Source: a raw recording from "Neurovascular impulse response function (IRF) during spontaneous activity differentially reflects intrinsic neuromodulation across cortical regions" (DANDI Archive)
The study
The authors use widefield imaging of dorsal cortex in awake, head-fixed mice to follow spontaneous neuronal calcium, haemoglobin and neuromodulator signals, and test whether the coupling between neuronal activity and haemodynamics depends on neuromodulation.

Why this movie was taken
It is one of many recordings, some made before and after noradrenergic receptor blockade; this one is from 70 to 80 min after injection. The female Thy1-jRGECO1a mouse has an implanted cannula and a window over one hemisphere (anterior up; may be rotated or mirrored). Left: jRGECO1a, population neuronal calcium. Right, same field: total haemoglobin from reflectance (blood volume). Brighter is above each pixel's clip median, darker below: calcium -6.9 to +16.0% dF/F, haemoglobin -3.7 to +5.8 µM. The 54 s excerpt has 181 frames, 0.3 s apart; every second haemoglobin frame is interpolated. No stimulus is given. Whisking and body movement rose at about 40-44 s; pupil diameter was 6-9% of eye diameter before and peaked at 13% at 42-44 s. Single cells are not resolved. Images are smoothed and masked; calcium was corrected for haemoglobin absorption, but vessel artefacts can remain; motion and bleaching were not corrected for this clip. No spatial scale. The clip was not chosen for its content.

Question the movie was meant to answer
Under noradrenergic blockade, how do cortical calcium and blood volume vary in space and time, and how do they relate to each other and to arousal?

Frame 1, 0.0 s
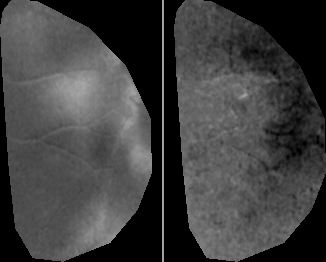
The dorsal cortex of one hemisphere is filmed here in an awake mouse. Its Thy1-expressing neurons, mainly excitatory pyramidal cells, carry jRGECO1a, so each region reports pooled calcium from cell bodies and their processes. Pial arteries, penetrating arterioles and capillaries supply these neurons. In other work, active neurons, interneurons and astrocytes release dilators, and blood volume rises one to a few seconds later. Locus coeruleus noradrenaline normally adjusts both neuronal excitability and vessel tone as arousal changes. With its receptors blocked, the recording asks how much of that coupling, and of its link to arousal, remains.

The animal starts with a small pupil. This fits low arousal, but blocking alpha-1 receptors can itself narrow the pupil by relaxing the iris dilator (in people, PMC11451146), so here pupil size is an uncertain guide to state. Its cortex is not uniformly quiet: neurons in a broad central patch, probably somatosensory cortex, are more active than their surroundings, as are groups along the lateral margin and in a posterolateral band. Blood volume does not match this map. Lateral and anterolateral cortex holds about 2-2.5 µM less haemoglobin than its median, most clearly along branching vessels, while the active central patch is only near median. Vessels there may not yet have responded, or the lateral deficit may follow earlier activity or constriction; one frame cannot tell. Fine vessel lines in the calcium map are probably absorption or motion artefacts, not neuronal activity.

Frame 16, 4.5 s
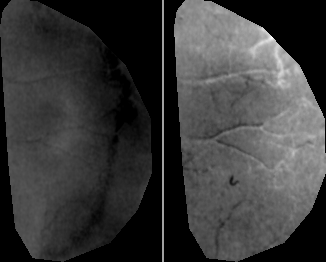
Cortical neurons pass through a rapid sequence of regional bursts and then fall into widespread low activity, while blood volume rises more slowly and only in part of the hemisphere. The central patch has faded by 0.3 s, as lateral-margin neurons flare briefly. Anterolateral neurons fire at 1.5-1.8 s, joined by the lateral margin at 1.8 s. Neurons just inside it, probably barrel cortex, follow by 2.4 s, and all three are active together at 2.7 s. The margin fires again at 3.3 and 3.9 s before activity collapses by 4.5 s, most deeply laterally. Synchronous pauses in recurrent excitation could explain this, because separate groups stop together.

Blood volume recovers first at the lateral margin, from about 1 s, then anterolaterally. By 4.5 s it is raised by 2-3 µM in anterolateral branching vessels, probably dilating pial arteries, and in lateral tissue, while central-medial and posterior cortex stays near or below median. The anterolateral maximum, at 4.2-4.5 s, comes about 1.5-2 s after the second and larger anterolateral burst, as expected if neurovascular coupling persists under blockade. Coupling is not uniform, however: the first central patch produced no local rise over the next 3 s, weakening the idea that its vessels were merely late.

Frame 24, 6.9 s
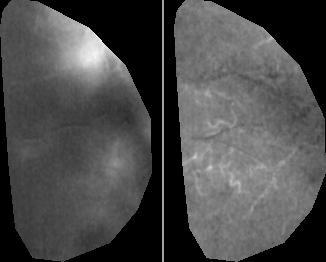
Local cortical networks leave the low-activity state one after another, while the vessels still appear to be answering earlier activity. Anterolateral neurons, probably frontal motor or orofacial cortex, activate at 5.1 s, weaken by 5.7 s, then return along the margin at 6.0 s. A lateral, probably barrel-region population flares at 6.3-6.6 s and largely fades by 6.9 s, as anterolateral activity reaches its strongest. Such separate, repeated bursts suggest recurrent excitation regenerating regionally, without needing a global arousal signal.

Blood volume moves the opposite way at the lateral edge: anterolateral branches lose about half of their excess, and lateral-margin tissue falls below median by 6.9 s. This follows the deep lateral calcium trough by about 2 s, consistent with withdrawn dilator drive, though passive recoil would look similar. Meanwhile tortuous medial and central vessels, probably small pial arterioles, fill without a matching strong local calcium burst, so conducted dilation or spontaneous vasomotion could contribute. The paired edges on long vessels show slight brain motion, so their apparent volume changes are less reliable.

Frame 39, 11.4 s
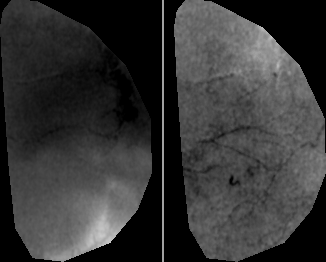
Anterior and posterior cortical networks separate into opposite states. Lateral neurons, probably barrel cortex, burst at 7.5 s. Anterolateral neurons pause at 7.8 s while central, lateral and posterior groups are active, then fire strongly again at 8.4 s and decline through a weaker burst at 9.3-9.6 s. After a brief rise along the lateral margin and in central cortex at 10.5 s, the anterior half falls into a deep low-activity state by 11.4 s as a posterolateral population, probably higher visual or auditory cortex, activates. This looks more like alternating regional recurrent activity than a uniform change in arousal.

Anterolateral blood volume, which had never fully returned to median, climbs again to about 2 µM by 10.2-10.8 s, about 2 s after the 8.4 s burst, and stays raised at 11.4 s as calcium collapses. The lateral margin instead empties until 8.4-9.0 s, a few seconds after its 4.5-6 s quiet period, and recovers to about median by 10-11 s, about 2-3 s after its 7.5-8.1 s activity. These delays support local coupling under blockade. Posterior tissue shows no filling after its 7.8-8.4 s activity. The medial and central arterioles lose their excess and fall below median, and one curled segment darkens most clearly, as it did around 3-4 s, which suggests repeated local constriction.

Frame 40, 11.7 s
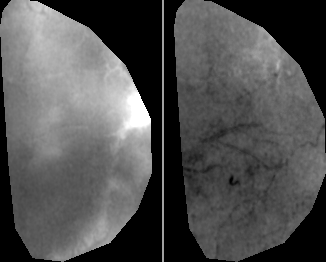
Anterior networks leave their low-activity state almost together, reversing the front-to-back pattern within 0.3 s. Neurons from frontal-medial to central cortex rise above median, and a lateral population, probably barrel or orofacial somatosensory cortex, fires most strongly at the margin, just beside the deepest part of the trough. Meanwhile posteromedial activity drops and the posterolateral band weakens. A synchronous down-to-up transition, in which recurrent excitation reignites after a shared pause, fits this speed and breadth; thalamic drive could also trigger it.

Blood volume barely changes by comparison, so haemoglobin absorption cannot explain most of the flip, and the preceding trough was probably largely neuronal too.

The anterolateral vascular excess is fading, and medial to central cortex stays below median even as neurons there activate. The vessels are probably still following the earlier decline; any dilation driven by this burst has not yet appeared.

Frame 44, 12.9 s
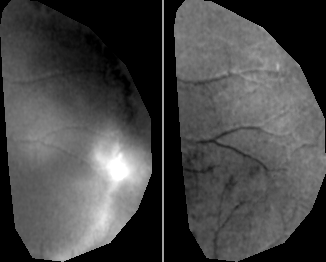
The shared up state breaks apart from front to back, as posterior networks activate while frontal ones shut down. Anterior, central and lateral neurons are strongly active together at 12.0 s. By 12.3 s the lateral burst has collapsed, leaving a central-medial population and a posterolateral focus active. A separate lateral group, probably posterior barrel or neighbouring auditory cortex, ignites at 12.6 s and dominates by 12.9 s, joined to the posterolateral band as central activity fades. Because these foci start apart, corticocortical or thalamic relay seems likelier than one continuous wave. The frontal trough probably reflects lost recurrent drive.

Blood volume rises modestly across frontal and central-lateral tissue by 12.9 s, about 1 s after the anterior burst, probably the start of the dilation previously missing, while anterolateral tissue keeps losing its earlier excess. Posteromedial tissue stays about 1 µM below median. The long vessels show dark cores with bright edges, which suggests brain motion rather than constriction.

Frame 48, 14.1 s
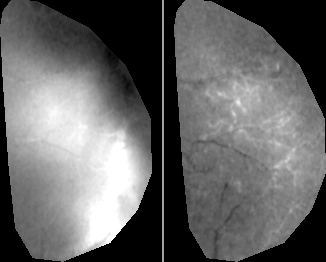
Central and posterior networks pause briefly, then reactivate together more strongly, while frontal and anterolateral neurons stay below median. The posterior-lateral burst persists at 13.2 s as central neurons join it, but activity drops almost everywhere at 13.5 s. Central and lateral groups recover by 13.8 s, and by 14.1 s the lateral focus and posterolateral band have merged into one intensely active strip, about 16% above median, probably spanning posterior barrel, auditory and lateral visual areas. A shared lapse in recurrent or thalamic drive, followed by rebound, could explain this. Blood volume shows no matching dip, so the pause is unlikely to be an absorption effect.

Fine branching vessels across central cortex fill from about 13 s, 1-1.5 s after the 12.0 s burst, and lateral branches follow by 14.1 s, about 1-1.5 s after their focus ignited. This supports local arteriolar dilation under blockade. Anterolateral tissue, where neurons have been quiet since 12.6 s, loses its remaining excess, and posteromedial tissue recovers toward median. The strongest strip has probably not yet had its full vascular response.

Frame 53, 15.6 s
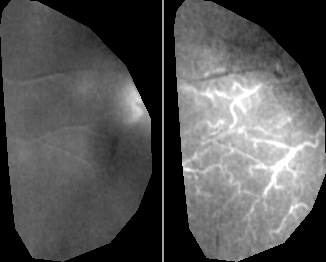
Pial arteries and the tissue they supply now mount the strongest blood-volume response so far, the delayed answer to the run of central and lateral-posterior bursts since 12 s. Central and lateral arterial trees, already filling at 14.1 s, keep filling and carry 3-4 µM more haemoglobin than their median by 15.6 s. Lateral and central arterioles rise first and medial ones about 0.5-1 s later. Medial and posterior branches join although posteromedial neurons fired little, suggesting dilation conducted along arterial walls or inflow through shared trunks. Anterolateral tissue, where neurons have stayed mostly suppressed, instead loses blood volume. The pupil remains small, so this response under blockade need not reflect an arousal surge.

Neuronal activity meanwhile breaks apart. Central activity drops at 14.4 s while the posterolateral group persists; central and lateral-margin populations reignite at 14.7 s, and the central patch peaks at 15.0 s. By 15.6 s most cortex is quiet except one lateral-margin focus, consistent with recurrent networks shutting down regionally.

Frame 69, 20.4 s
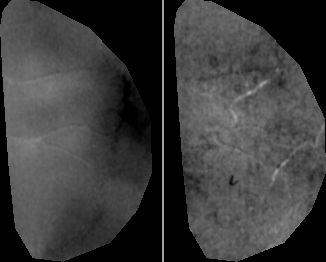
The vascular response now peaks and then unwinds, even as neurons fire again. Pial arteries and surrounding tissue reach their greatest blood volume at about 16.2-17.4 s, 3.5-4.6 µM above median, roughly 2-3 s after the strongest central and posterolateral calcium. Fine branches empty first and trunks last, and most cortex is near or below median by 20.4 s; the last step, after 19.8 s, is shared by almost the whole field, so it is systemic or optical rather than local. The curled central segment darkens well below its surroundings from 18.0 s, its third constriction in about 8 s steps, like arteriolar vasomotion. The long medial vessels peak about 1 s later than the arterioles and fade more slowly, favouring veins draining the earlier inflow.

Central neurons rebound at 15.9 s, then activity lapses widely at 16.5 s. A brief anterolateral burst follows at 16.8 s, and strong lateral-margin and posterolateral bursts at 17.7-18.0 s; the margin fires again at 18.6 s. Lateral cortex is deeply quiet by 19.5 s and still is at 20.4 s, with modest medial-central activity. None of these bursts produces clear filling. They arrive while vessels are already full and emptying, so recoil may mask new dilation. Blood volume is near median during the late lateral trough, so concurrent absorption alone is unlikely to explain it.

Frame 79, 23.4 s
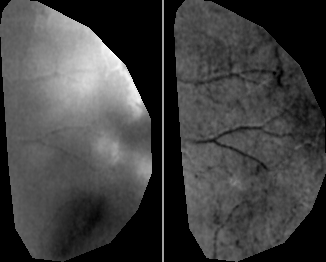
Neurons reignite from the edge of the hemisphere inward while the vessels finish losing their earlier excess. The lateral trough spreads into anterolateral cortex at 21.0 s; central-anterior neurons recover modestly at 21.3 s and lateral-margin neurons by 21.9 s. A strong anterolateral strip, probably orofacial sensorimotor cortex, is active at 22.5 s while central and posterior networks are suppressed. It weakens at 22.8 s as a separate lateral focus lights up, then activity returns across frontal-central cortex by 23.4 s with a second, probably barrel, focus. Posterior neurons stay quiet. Regional recurrent excitation, possibly thalamically driven, could do this without an arousal surge, as the pupil is still small.

The long forked vessels fade from 20 s and are darkest at about 23.4 s, later than the arterioles around them; as probable veins they are draining rather than constricting, with small edge shifts from motion added. Lateral tissue also empties, 2-4 s after its neurons fell silent, reaching about 2.5 µM below median at the margin. The constricted curled segment instead recovers and is fuller than its surroundings by 22.2 s, suggesting local vasomotion. Dilation from the new bursts has not appeared.

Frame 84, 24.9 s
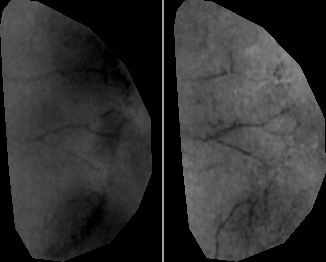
The anterior up state contracts to the lateral margin and then collapses, while blood volume starts to answer the earlier bursts. Frontal-central activity fades by 24.0 s, as lateral-margin neurons, probably orofacial or barrel cortex, fire intensely and posterior neurons briefly recover. Frontal-medial neurons join at 24.3 s, but only modest central and frontal-medial activity remains at 24.6 s. By 24.9 s most cortex is quiet, deepest anterolaterally and posterolaterally. Adaptation or inhibition after strong recurrent firing could shut these networks down. The posterior swing occurs with little matching blood-volume change, so absorption does not explain it.

Anterolateral vessels and tissue recover from 1.5-2 µM below median at 23.4 s to near or slightly above it by 24.9 s. The rise begins 1-2 s after the 22.5 s burst and builds after the equally strong one at 23.4 s, probably the dilation previously missing; the lateral part of the anterior trunk recovers too. Posterior branches stay below median after neuronal suppression there, consistent with regional coupling under blockade. The long central vessels recover only partly.

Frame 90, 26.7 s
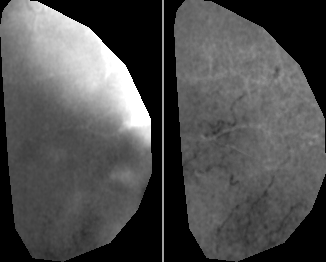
Anterior and anterolateral networks ignite together in one of the strongest bursts so far, after two failed recoveries. Central-anterior neurons rise slightly at 25.2 s but fall silent by 25.5 s, most deeply along the anterolateral margin. A lateral-margin focus, probably orofacial or barrel cortex, flares at 25.8 s, and frontal neurons are modestly active at 26.1 s before another lull at 26.4 s. Within the next 0.3 s, neurons from frontal cortex to the lateral margin fire intensely, while most central and posterior cortex stays out apart from a small lateral patch. Release from a shared pause, through recurrent or thalamic excitation, fits this speed; the pupil is still small.

Blood volume barely changes during the burst, so absorption cannot explain it and any dilation is still to come. By 25.2 s it had stepped up by about 0.8 µM across almost the whole field, too broadly for local coupling alone; the anterolateral excess, larger than that step, then fades, probably following the 24.9-25.5 s trough. Tortuous medial arterioles dip below median. Long trunks flip from deficit to excess between 25.2 and 25.8 s with paired edges, suggesting motion.

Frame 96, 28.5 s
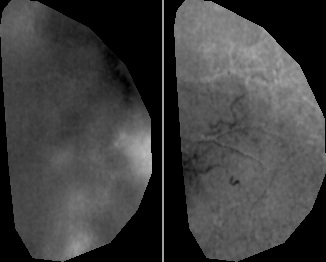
Blood vessels now answer the strong anterior burst within nearly the same territory, while the neurons that drove it fall silent. Frontal to lateral-margin neurons stay intensely active through 27.0 s, then collapse by 27.3 s. Frontal-anterolateral vessels and tissue fill from about 27.6 s and are about 1-1.5 µM above median by 28.5 s, 1.5-2 s after the burst, as local dilation that persists under blockade would predict. The lateral margin, which fired as strongly, fills only slightly, so the response does not simply scale with calcium.

Central and medial arterioles outside that territory darken further, probably by constriction or by flow diverted to the dilating bed; the curled segment is one of them. Posterolateral branches instead recover toward median. Their recovery begins by about 26.4 s, before posterior neurons fire modestly at 27.0 s, so release from the earlier constriction or recoil must contribute.

A weaker central-anterior rebound at 27.6 s fades, suggesting these networks restart only partly after adaptation. By 28.2 s activity has moved to a lateral-margin population behind the original burst, probably barrel or auditory cortex, and to a posterior focus, probably visual cortex. Anterolateral neurons are deeply quiet again at 28.5 s.

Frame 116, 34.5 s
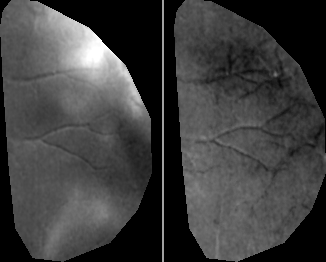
Frontal and anterolateral vessels complete their response to the earlier burst and then go into deficit, while neurons in the same territory only slowly restart. Frontal-medial, lateral and posterior populations fire together at 29.1 s, but most cortex is quiet by 29.7 s, and the lateral margin stays deepest until about 31 s. Activity returns at the lateral margin by 31.2-31.5 s, posteriorly from 32.1 s and in central-anterior cortex at 33.6 s. The lateral margin flares at 34.2 s, and an intense anterolateral burst, probably orofacial or frontal motor cortex, follows at 34.5 s. Regional recurrent or thalamic excitation could drive this while the pupil is still small.

Frontal-anterolateral filling peaks at 28.8-29.4 s, about 2 s after its burst. The deficit that follows begins laterally by 31.5 s, is deepest (about 2.5 µM) at 33 s and is already easing slightly when the burst arrives; withdrawn dilator drive during the long quiet period, with constriction or recoil, probably causes it. The burst is not an absorption effect, because the deficit precedes it. The 29.1 s activity draws little filling. Medial vessels recover from 30 s without local firing, and posterior tissue only reaches median, so neither is clear evidence of coupling. The paired edges on the trunks at 34.2 s show motion.

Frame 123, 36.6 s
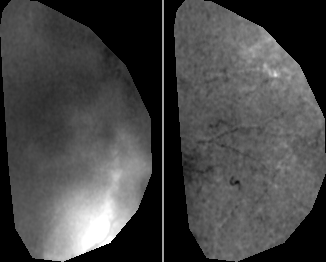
Activity shifts from front to back, and posterior networks fire two successive bursts, the second much stronger. The anterolateral burst shrinks to a weak focus by 35.1 s, and most anterior cortex is quiet at 35.4 s. Posterior neurons, probably in visual cortex, are active from 34.8 to 35.4 s, fall silent at 35.7 s as a lateral-margin focus fires, and resume by 36.0 s together with a central-anterior population. Those anterior and margin groups then fade, while posterior activity becomes intense at 36.3-36.6 s, joined by a lateral strip. Recurrent or thalamic drive that lapses and rebounds could do this, as in the earlier paired bursts; the pupil is still small.

Anterolateral vessels and tissue refill from about 2 µM below median and exceed it by 36.0-36.6 s, 1.5-2 s after their burst, the largest gain after any anterolateral burst. This again supports local coupling under blockade, although the deficit had begun to ease before the burst. Posterior tissue shows no clear filling about 1.5-2 s after its first burst, so its response is weak or late. Haemoglobin absorption therefore cannot explain the posterior signal. Small tortuous arterioles, medial and central, drop below median from 36.0 s, including the same curled segment that constricted before.

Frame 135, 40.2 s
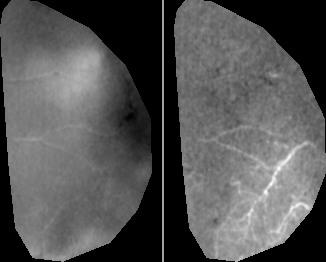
Posterior arteries now deliver the filling that was missing at 36.6 s, so that response was late rather than weak. Posterior neurons have passed their peak by 36.9 s, though some stay active through 38.4 s. The lateral-posterior arterial trunk and the tissue beside it reach half of their rise at about 37.2-37.5 s, and its posterior branches and tissue mostly at 37.5-38.1 s, 1-1.5 s after the strongest posterior calcium; the trunk is more than 4 µM above median by 38.4-39.0 s. This lateral-to-posterior order could reflect dilation conducted along the arterial wall or inflow spreading downstream, but the differences are close to the sampling interval, and the lateral neurons had also fired. The curled segment loses its deficit after 38.4 s. The long medial trunks brighten with dark edges at 38.4 s, so brain motion contributes there.

Lateral-margin neurons burst at 37.8 s, then stay deeply quiet. Anterolateral neurons fire at 39.0 s. Between 39.9 and 40.2 s activity steps up across frontal-central cortex and, more weakly, medial cortex. Movement begins about then, so rising arousal may contribute, but recurrent reactivation alone could suffice. Frontal-central tissue shows no filling yet.

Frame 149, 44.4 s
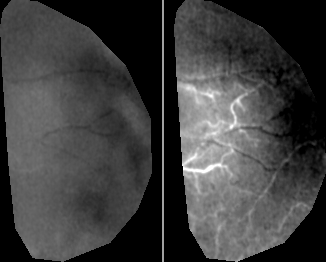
Movement and the rising pupil now accompany the broadest sustained activation so far, and arteries near the midline answer it strongly. Central-medial neurons, probably limb and trunk sensorimotor areas driven by the movement, keep rising from 40.2 s and reach about 14% above median at 41.4-42.3 s, while posterior and posteromedial neurons rise by 6-7%. Activity fades by 43.8 s, and by 44.4 s most cortex is quiet.

Posteromedial vessels are filling by 40.8 s, where the earlier posterior filling had already been spreading. Arteries at the midline follow, the posterior ones first and the anterior ones from 41.7-42.0 s, about 1-1.5 s after medial neurons activate. The tortuous central branches lag the anterior midline arteries by up to 0.6 s. This posterior-to-anterior and medial-to-lateral order is opposite to the slightly earlier, stronger anterior neuronal onset, so inflow from midline arteries, with dilation conducted along their walls, may set it.

Lateral and frontal tissue instead empties progressively, to 3.7 µM below median at the lateral margin. Lateral-margin neurons were mostly quiet from about 38 s, and over the whole cortex the tissue that fills is largely the tissue that was active, so withdrawn dilator drive is a likely cause; constriction or diverted flow could add to it. The frontal-anterolateral deficit follows modest activity near 40 s and departs from simple local coupling. The posterolateral trunk also fades. Long smooth vessels, probably veins, turn dark in both signals, so motion or absorption may contribute.

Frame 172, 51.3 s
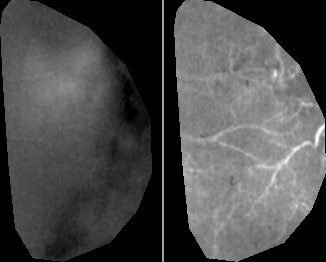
The vascular response shifts from midline arteries to the lateral supply around a strong lateral burst. A lateral-margin focus appears by 45.6 s and is intense at 46.8-47.1 s, probably in barrel cortex; only weaker central-anterior and margin activity remains at 48.0-48.9 s. Most cortex is quiet at 50.1 s, before modest frontal-central reactivation at 51.3 s beside a deep lateral trough.

Medial arteries empty from about 45 s, 3-4 s after their neurons' peak. The lateral trunk, probably a middle cerebral branch, fills in sequence: its lateral end rises steeply from 48 s, about 1.5 s after the burst, its middle by 49 s and its posterior part by 49.8-50.4 s, although posterior neurons stay quiet. Dilation conducted along the wall or inflow moving downstream would produce this better than local coupling alone. The trunk is still largely full at 51.3 s. Lateral tissue had begun recovering by about 45.5 s, before the strong burst, so release from earlier constriction contributes. Frontal and anterolateral tissue refills mainly after 47 s, without strong local activity.

The long smooth vessels stay dark until about 48 s, then brighten by 50.4-51.3 s, slightly later than the tissue around them. Delayed venous filling explains this slow reversal better than motion, which shows as rapid jitter.

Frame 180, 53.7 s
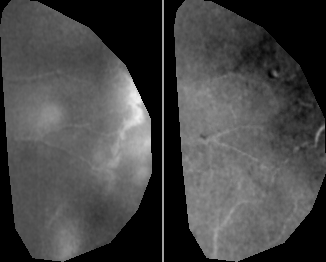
Lateral cortical networks leave their trough and reignite repeatedly, while the arteries supplying them empty. A lateral-margin population, probably barrel cortex, fires intensely by 52.2 s as frontal-central activity fades. At 52.8 s activity spans the anterolateral margin and a posterolateral strip. By 53.4 s it has moved behind the original focus, and central and posterior groups have joined. The margin flares again at 53.7 s, suggesting regional recurrent or thalamic drive.

Anterolateral and lateral tissue, already past its maximum at 50-51 s, keeps losing blood volume: the lateral margin and anterolateral cortex are below median by 52.2 s, and the lateral trunk empties from its lateral end. The decline therefore began during the lateral quiet period of 50-52 s, as withdrawn dilator drive with recoil or constriction would predict, although it also reaches frontal tissue near recent activity. No dilation from the 52.2 s burst has appeared. The bright seam at the lateral edge brightens in bursts and darkens in troughs without following the blood volume over it, so it is an optical feature of that site that amplifies the neuronal signal, not changing haemoglobin absorption.

The long medial vessels stay filled as the arteries empty, favouring veins draining earlier inflow.

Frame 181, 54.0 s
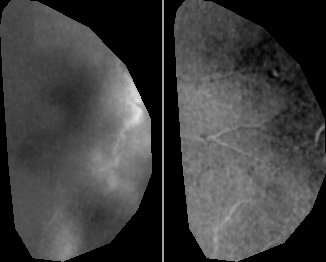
Central networks drop out while lateral and posterior ones stay partly active, so cortical activity is still regional as the recording ends. The central-medial population that joined at 53.4 s falls silent within 0.3 s, and a trough opens from there toward anterolateral cortex. Brief recurrent firing stopped by adaptation, inhibition or lost thalamic drive could do this. Lateral-margin neurons weaken but still fire, the posterior, probably visual, group persists, and anterolateral neurons recover slightly.

Blood volume changes little, and the tissue under the central trough stays slightly above median, so haemoglobin absorption is unlikely to explain the central collapse.

Anterolateral and lateral-margin tissue is still losing blood volume, 2-3 µM below median, 1.8 s after the 52.2 s burst, when several earlier bursts had begun to fill their territory. Bursts arriving on emptying vessels drew little or no net filling before, at 17.7 s and 29.1 s. Under blockade, this response is therefore late, masked by ongoing constriction or recoil, or absent; the clip ends before this can be settled.

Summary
Excitatory cortical networks fire in brief regional bursts separated by shared pauses, and blood volume follows in the same tissue about 2.4 s later. With the pupil small, activity moved between anterolateral, lateral, central and posterior populations, sometimes reversing within 0.3 s (11.4-11.7 s). Central and lateral-posterior firing from 12 to 15 s drove the broadest filling, which peaked at 16.2-17.4 s and had largely gone by 20.4 s. An intense anterior burst at 26.7-27.0 s was followed by frontal-anterolateral filling that peaked at 28.8-29.4 s. Two posterior bursts (34.8-35.4 and 36.0-36.6 s) were followed by posterolateral filling from 37.2 s. Around the movement, central-medial neurons were intensely active at 41.4-42.3 s and medial arteries filled, while frontal and lateral tissue emptied. A lateral burst at 46.8-47.1 s was followed by filling that ran along the lateral trunk from 48 to 50.4 s. Regional firing continued at 54.0 s over a lateral blood-volume deficit. Recurrent excitation, thalamic drive, adaptation and inhibition are probable causes; none was measured.

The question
Partly. Under blockade, calcium varied quickly and regionally, and blood volume varied more slowly, mostly below 0.13 Hz. Local calcium, delayed and smoothed, predicted local blood volume (mean correlation 0.55; at most 0.37 when the two were misaligned in time), and prediction faded with distance, so substantial local coupling remained. Single bursts were uneven: the 17.7-18.6 s, 29.1 s and 52.2 s bursts drew little or no net filling. Much of this unevenness depended on the vessels' starting state, since blood volume reverted toward its median anyway and local bursts added about 1.5-3 µM to that course. In the one arousal episode (40-44 s), tissue that filled was largely tissue that had been active, but movement and arousal cannot be separated. In this animal's clip before injection, local differences in blood volume still followed calcium within about 1-1.5 s, but the hemisphere-wide averages did not follow at 2.4 s and tended to oppose each other. Under blockade the averages moved together at that delay. This would fit loss of a noradrenergic signal opposing dilation, but the untreated animal was moving and had a larger pupil, so state and motion artefact could also explain it. The small pupil is itself ambiguous, because alpha-1 blockade can narrow it (in people, PMC11451146).

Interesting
First, filling ran along arteries rather than only appearing where neurons fired. The lateral trunk filled from its lateral end to its posterior part over 1-2 s (48-50.4 s) while posterior neurons were quiet, and midline arteries filled before tortuous central branches (41.7-43.2 s). Dilation may conduct along arterial walls, for which arterial endothelial gap junctions are needed in other work (PMC12337775), although passive inflow is possible. Confidence is moderate; imaging one artery's diameter with and without those junctions would test it.

Second, one curled central segment emptied and refilled repeatedly: it was darkest at about 4, 11, 19, 29, 38 and 46 s, a period near 8-9 s (0.11 Hz), while neighbouring tissue did not follow. This looks like arteriolar vasomotion persisting under adrenergic blockade; in rats, vasomotion near 0.1 Hz was largely independent of neuronal activity (PMC12715225). It was weak before injection. Confidence is moderate to high that the rhythm is vascular, because motion would give paired edges, but low about its cause; imaging diameter with smooth-muscle calcium would decide. Such rhythms could also contribute to the deficits that followed filling elsewhere.

Third, anterior networks fell silent and reignited almost together (11.4-11.7 s, 26.4-26.7 s) while the pupil was small. These could be up-down transitions in a drowsy or sleeping animal; in other mice, NREM sleep brings larger blood-volume swings and tighter coupling (PMC7758068), as seen here. Confidence is moderate that the changes are neuronal, since blood volume barely moved, but low about sleep. Laminar recordings, EEG and thalamic silencing would test state and source.

